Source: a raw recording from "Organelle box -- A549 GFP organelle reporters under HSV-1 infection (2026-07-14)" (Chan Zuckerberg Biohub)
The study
Live A549 human lung adenocarcinoma cells, each well carrying one GFP-tagged organelle marker, were left uninfected or infected with mCherry-tagged herpes simplex virus 1 (HSV-1) at MOI 3 and imaged on a spinning-disk confocal every 3 h.

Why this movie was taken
It is one uninfected control field (well A6) of 17 control and 32 infected fields filmed with this marker, a baseline for the infected wells. No one chose it for what it shows. Top left: GFP-tagged ATP1B3, a plasma membrane marker, as a maximum projection that may not span the cells' whole depth. Top right: label-free phase, one plane. Bottom left: the virus's mCherry channel, one plane; no virus was added here. Bottom right: Hoechst (DNA), one plane. There are 7 frames, at 0, 3, 6, 9, 12, 15 and 18 h after virus was added to the infected wells; 0.351 µm per pixel. Cells can move, divide or detach unseen between frames. Fluorescence is shown with gamma 0.7 and fixed contrast, and the brightest parts can saturate. Bleaching, drift and focus are uncorrected. Fields of one well may overlap and are not independent replicates.

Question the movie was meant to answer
Without virus, do the ATP1B3 signal, the cells and their nuclei change over 18 h, and if so how?

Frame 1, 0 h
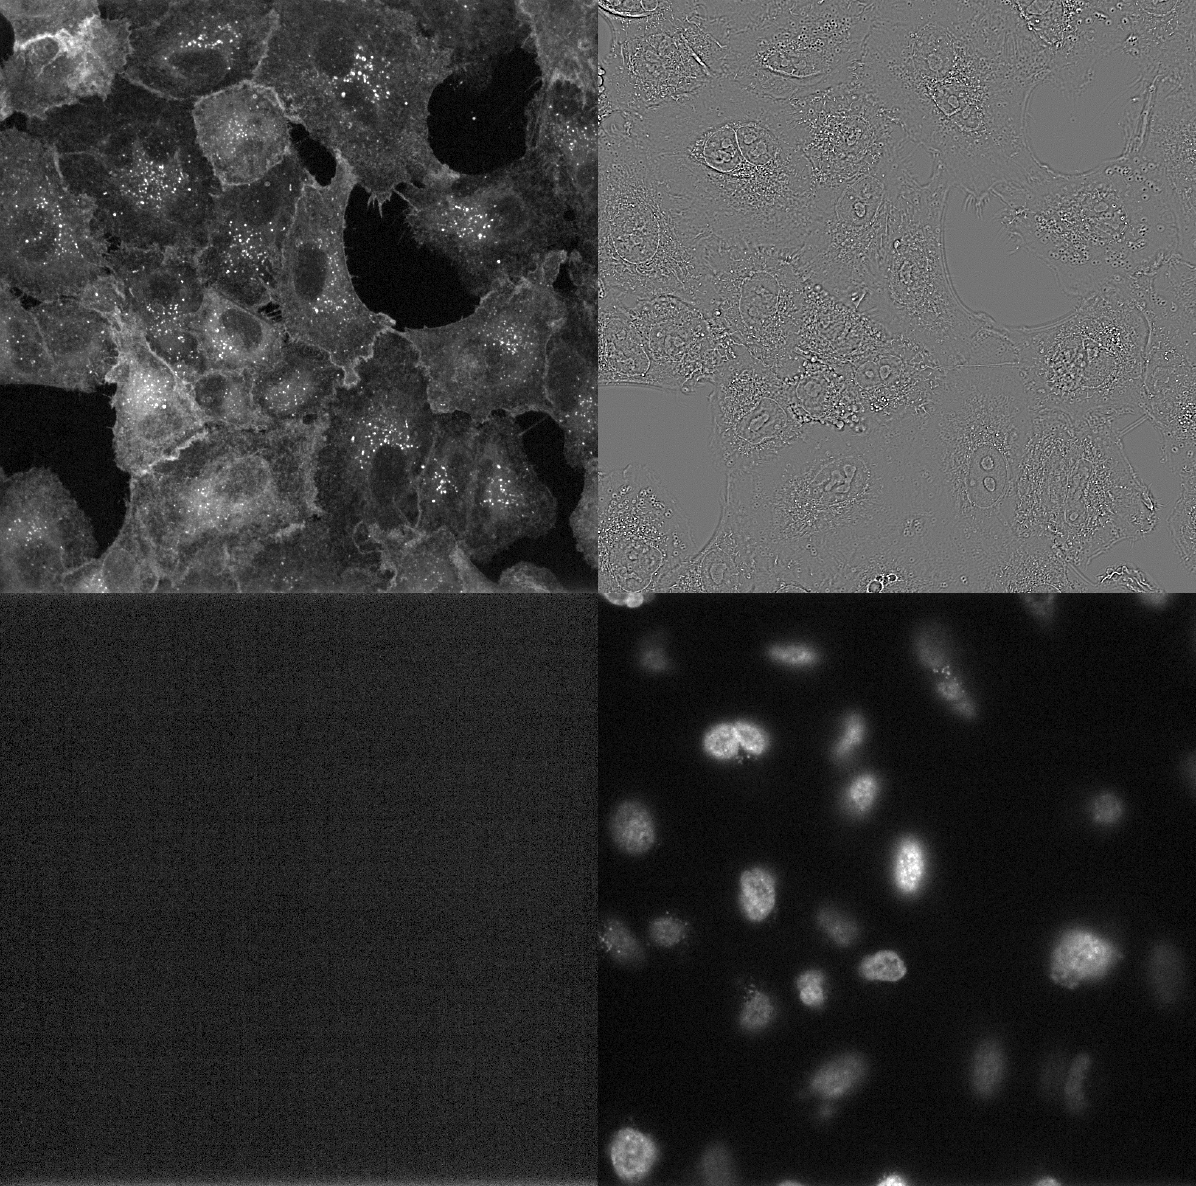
These A549 lung adenocarcinoma cells form a flat, nearly confluent epithelial sheet, with ATP1B3, the β3 subunit of the Na⁺/K⁺-ATPase, tagged with GFP. In other work, β subunits pair with the catalytic α subunit in the ER and help the pump fold and reach the plasma membrane, where it exports Na⁺ and imports K⁺; surface pumps are also endocytosed, then recycled or degraded. HSV-1 can remodel membranes, cell shape and nuclei, so this uninfected field asks what changes over 18 h without virus.

At the start, the cells are well spread and attached. ATP1B3 covers their surfaces and outlines many borders, ruffles and fine protrusions beside cell-free gaps. Many cells also hold bright puncta clustered near the nucleus, probably endosomes or lysosomes, although Golgi-derived carriers are possible without a second marker. Marker level varies between cells, through expression, cell thickness or both.

Most nuclei are oval with textured interphase chromatin, and I see no clear mitotic figure. One touching pair could be a binucleate cell, recent daughters or a deeply lobed nucleus. Small Hoechst specks beside some nuclei may be dye in acidic vesicles or cytoplasmic DNA. Granular cytoplasm in phase indicates abundant vesicles or lipid droplets. The mCherry channel shows only background, as expected without virus.

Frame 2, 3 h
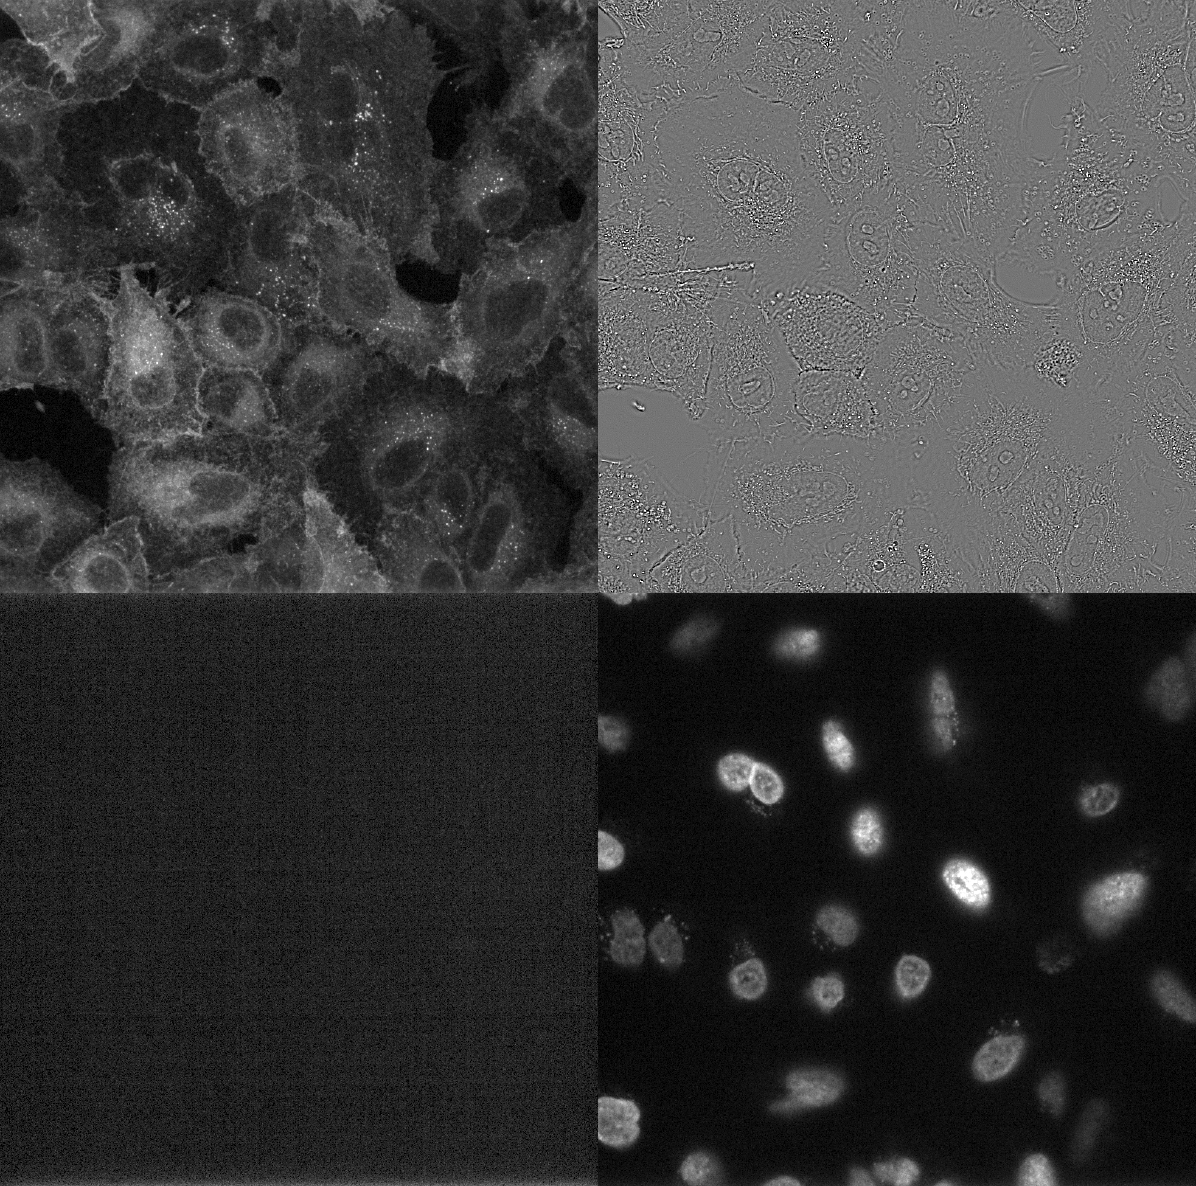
Without virus, the sheet is actively closing its gaps. Cells bordering the large central opening have spread and crawled into it, leaving only a small hole, and the gap above it has narrowed too. One brightly Hoechst-stained nucleus appears to have moved about 21 µm with its cell, a pace that fits ordinary epithelial migration, probably driven by actin-based protrusion at the free edges. A faster mover is possible: the nucleus that lay below the touching pair at 0 h has gone, and a bright nucleus now sits at the left edge with a long process trailing back, which would mean roughly 50 µm of travel if it is the same cell.

ATP1B3 still marks ruffled borders, but its bright puncta are fewer or dimmer in many cells, covering about half their earlier area across the sheet, while diffuse signal around the nuclei is clearer. This could be a shift from endosomes or lysosomes toward an ER pool, but nuclear rims and nucleoli are also sharper, so a change in the depth sampled may explain much of it.

The touching nuclei now show a clear boundary, arguing against one lobed nucleus. No obvious ATP1B3 border separates them, so a binucleate cell is likelier. Nuclei remain in interphase, with no clear mitosis, and mCherry stays at background.

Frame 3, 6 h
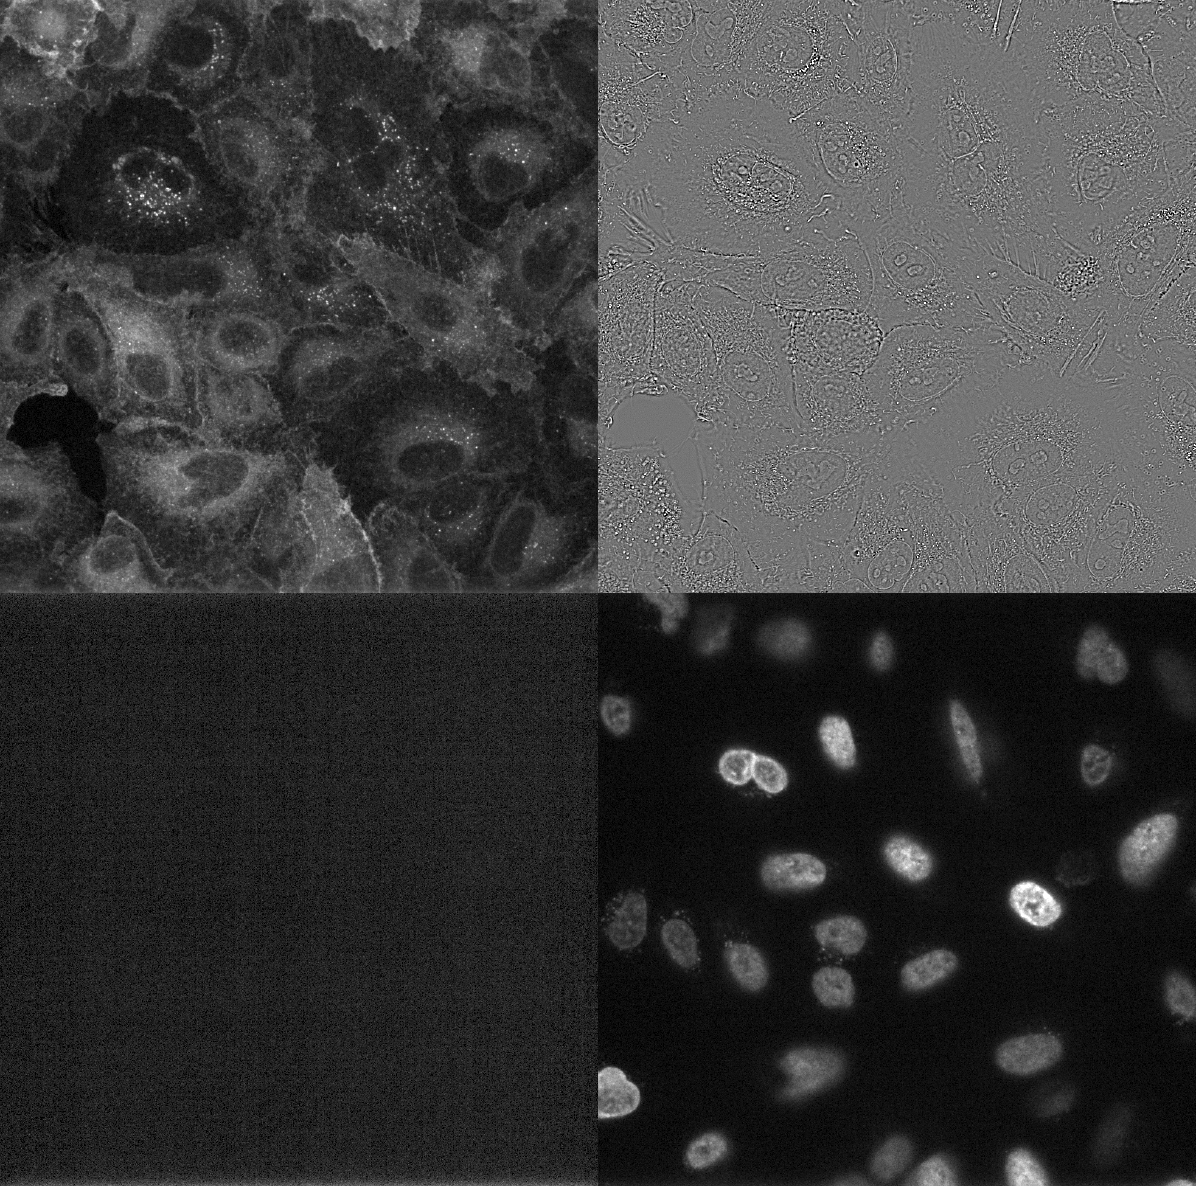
The uninfected sheet has nearly finished closing. Cells have sealed the central opening and the gap above it, and only a smaller opening remains near the lower left. The cell with the brightest nucleus kept advancing where the central gap had been, its nucleus moving about 25 µm. A newly visible nucleus below the touching pair probably belongs to a cell that migrated in from the left, since that cell had a long process along this path at 3 h and its edge nucleus is gone. That would be about 64 µm in 3 h, fast beside its neighbours, perhaps a return to ground it held at 0 h. Division cannot be excluded, but I see no mitotic figure, and the nucleus is large for a new daughter.

Several compact cells with bright ATP1B3 borders have flattened, with weaker edges and broader nuclei. Spreading probably lays their membrane out thinner, though bleaching or focus could contribute to the dimming.

The touching nuclei remain together, now sharing one ring of bright ATP1B3 puncta, which strengthens the binucleate reading. These puncta also argue against a sheet-wide loss of the vesicular pool. A granular body with faint Hoechst, probably a dying-cell remnant, has shifted about 30 µm. mCherry stays at background.

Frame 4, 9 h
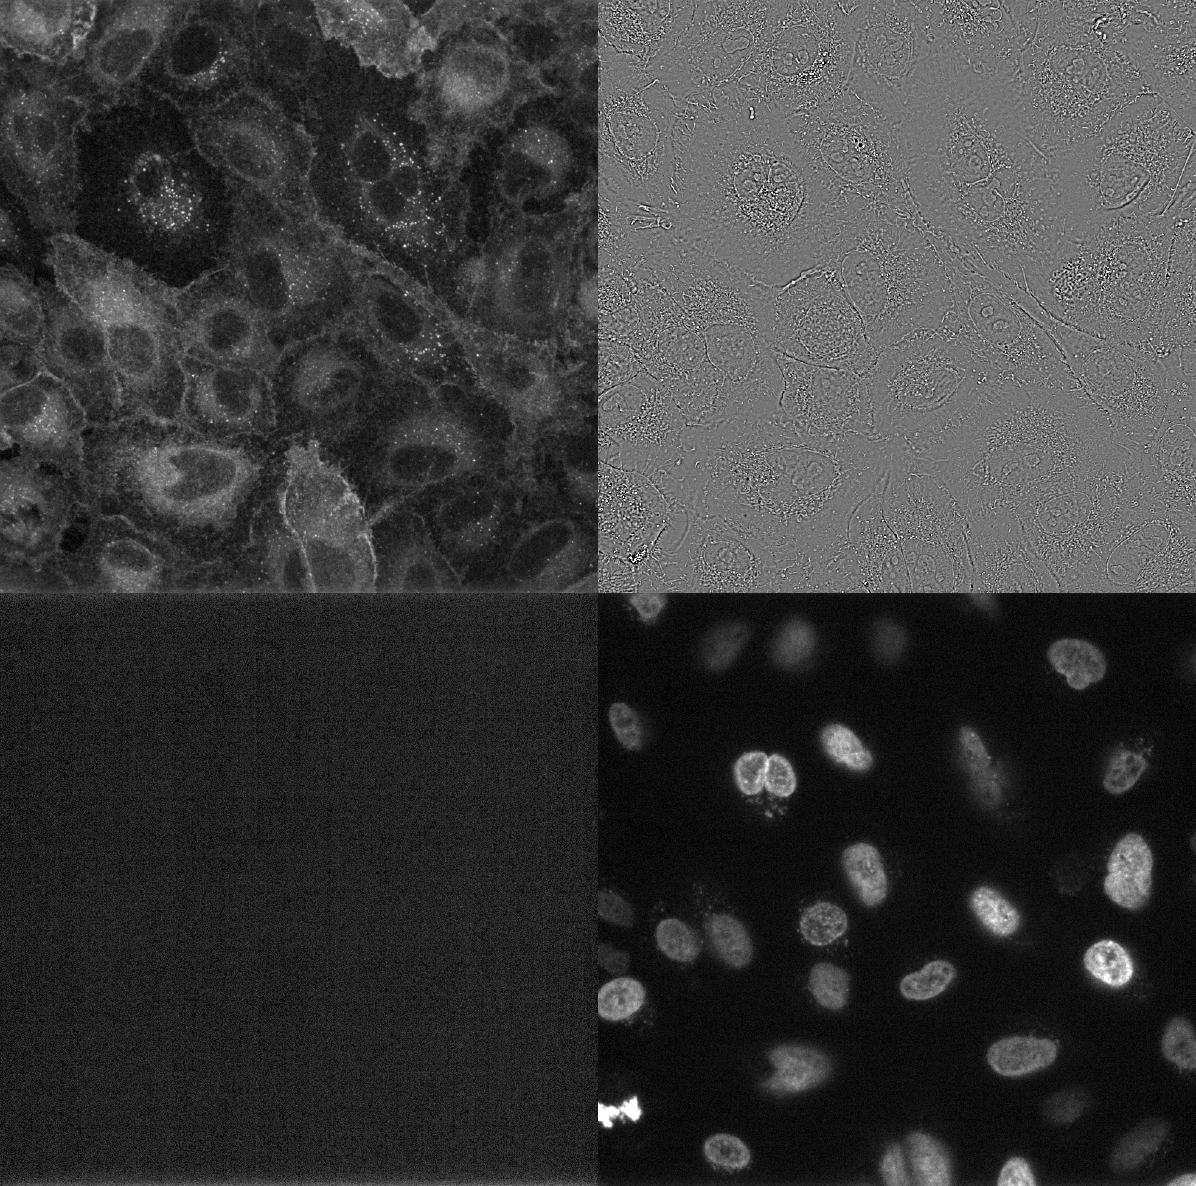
The uninfected sheet has closed its last large opening and keeps rearranging. Cells now cover the lower-left gap except for a small dark slit. Toward the middle, three neighbouring cells have streamed the same way, including the one with the brightest nucleus, their nuclei advancing about 25–37 µm, so motility continues after gap closure. This is probably collective crawling, with neighbours filling the space each leader leaves.

At the left edge, one cell's chromatin is now a compact, irregular, saturated Hoechst mass, where ATP1B3 signal is excluded. It is the first candidate mitosis, probably before anaphase, but apoptotic condensation is possible, and migration nearby prevents certain matching to a 6 h nucleus, although a large bright one lay at that spot.

The touching nuclei have turned together, and ATP1B3 puncta have gathered beside them where Hoechst specks also lie. That favours acidic endolysosomes, with dye trapped inside, over cytoplasmic DNA. Another cell shows two large ATP1B3-excluding ovals and a smaller third within one group of puncta, suggesting a second multinucleate cell. mCherry stays at background.

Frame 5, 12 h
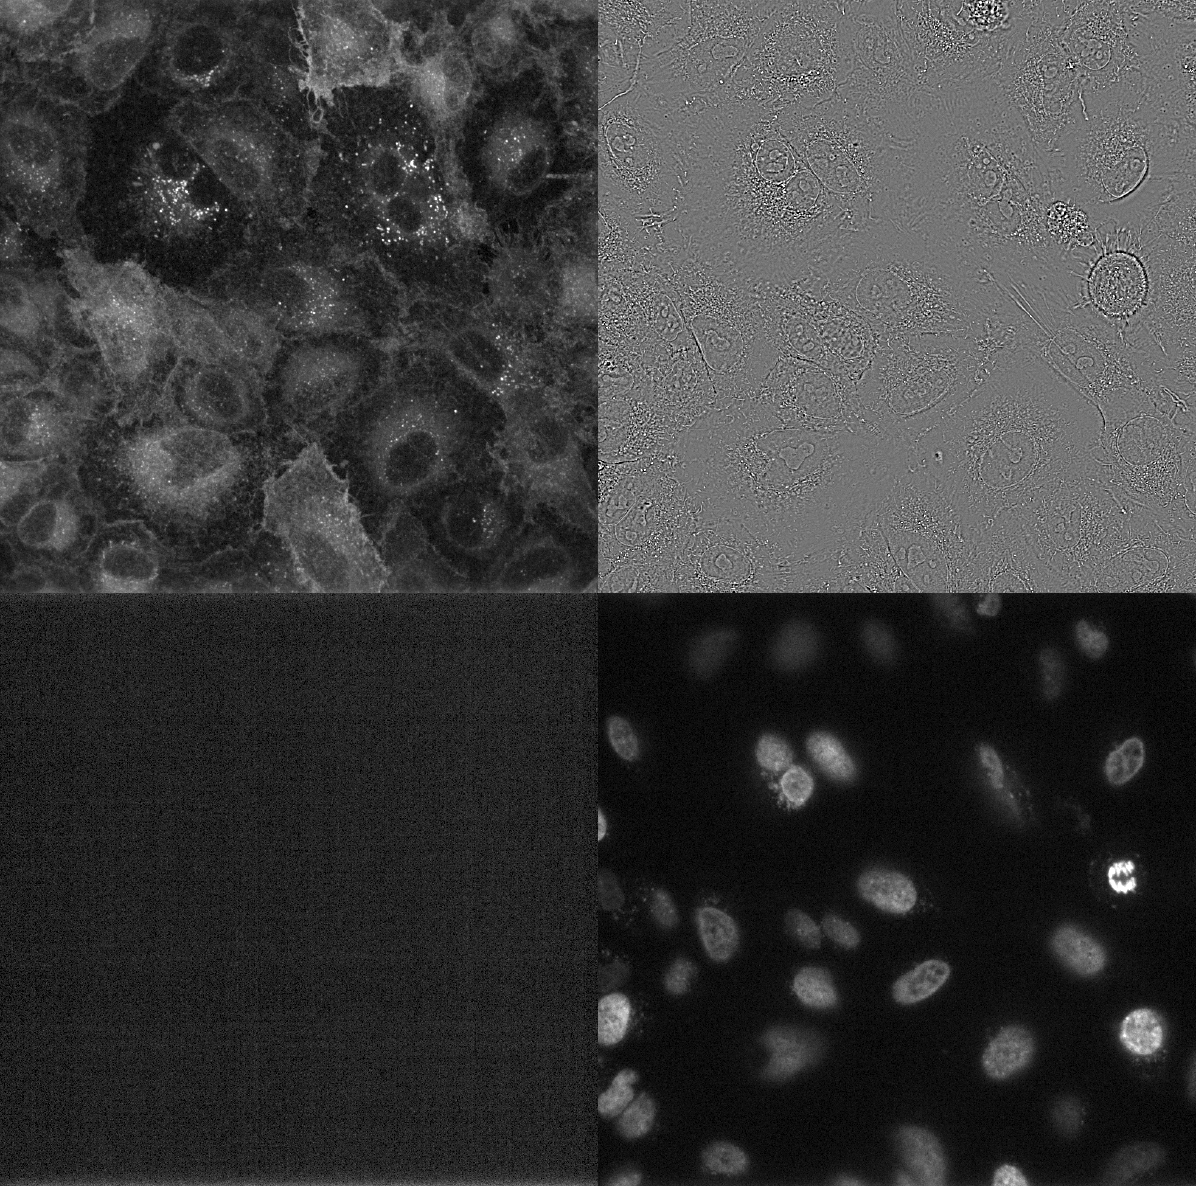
The uninfected cells are cycling as well as migrating. Near the right edge, a cell has rounded up in phase, held by retraction fibres, and its chromosomes form two saturated sets with arms trailing toward each other, as in early anaphase. A large interphase nucleus lay there at 9 h, so this cell probably condensed its chromatin, rounded and began segregating chromosomes within 3 h.

At the left edge, two adjacent nuclei replace the compact chromatin mass, supporting mitosis over apoptosis. Near the middle, a round, coarsely textured nucleus has been replaced by two small ones, each about half its area. Left of them, a 9 h nucleus beside the ATP1B3-bright ruffled cell has likewise given way to two small ones about 25 µm apart. The lobed nucleus at upper right may also have given two, since two ATP1B3-bright cells now lie there. These are probably daughters, though I saw none of these divisions and cells could have migrated in.

The brightest-nucleus cell moved another 26 µm or so. The touching-pair cell and the other multinucleate cell both show brighter, denser perinuclear ATP1B3 puncta, suggesting endolysosomal accumulation, although focus could contribute. mCherry stays at background.

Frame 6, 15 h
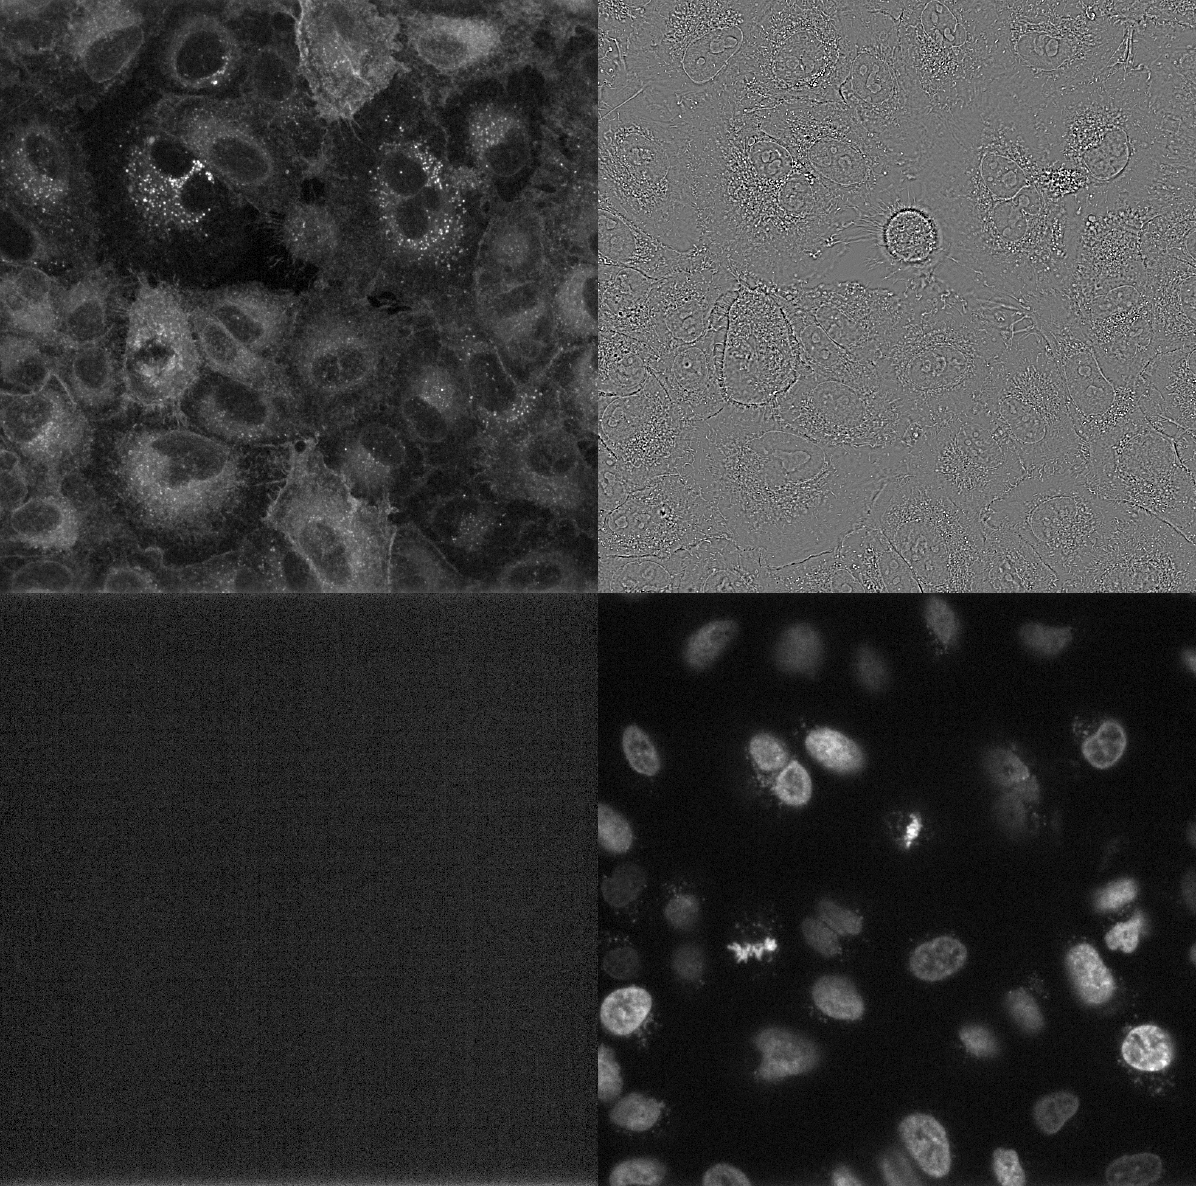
Division is now a leading activity in this uninfected sheet. The anaphase cell has finished segregating its chromosomes: two decondensed nuclei lie where it was, and its rounded body has flattened back into granular cytoplasm, so mitotic exit and respreading took under 3 h.

Two more cells have aligned saturated chromosomes into bar-like plates, as in late prometaphase or metaphase. One is round in phase, trailing retraction fibres, with dark ATP1B3-poor areas nearby, probably where rounding withdrew its margins. The other is a broad oval, less rounded; it probably descends from the ATP1B3-bright, ruffled cell there at 12 h, and ATP1B3 is excluded around its chromosomes.

Near the lower right, two smaller nuclei with nearly equal Hoechst signal replace one large nucleus, probably after an unseen division. The small middle pair has enlarged slightly, as daughter nuclei do while re-expanding.

In the multinucleate cell at upper right, two large nuclei now show clearly in phase within one ring of ATP1B3 puncta. A smaller third ATP1B3-excluding oval beside them coincides with a faint Hoechst lobe, so it is probably a third, small nucleus. mCherry stays at background.

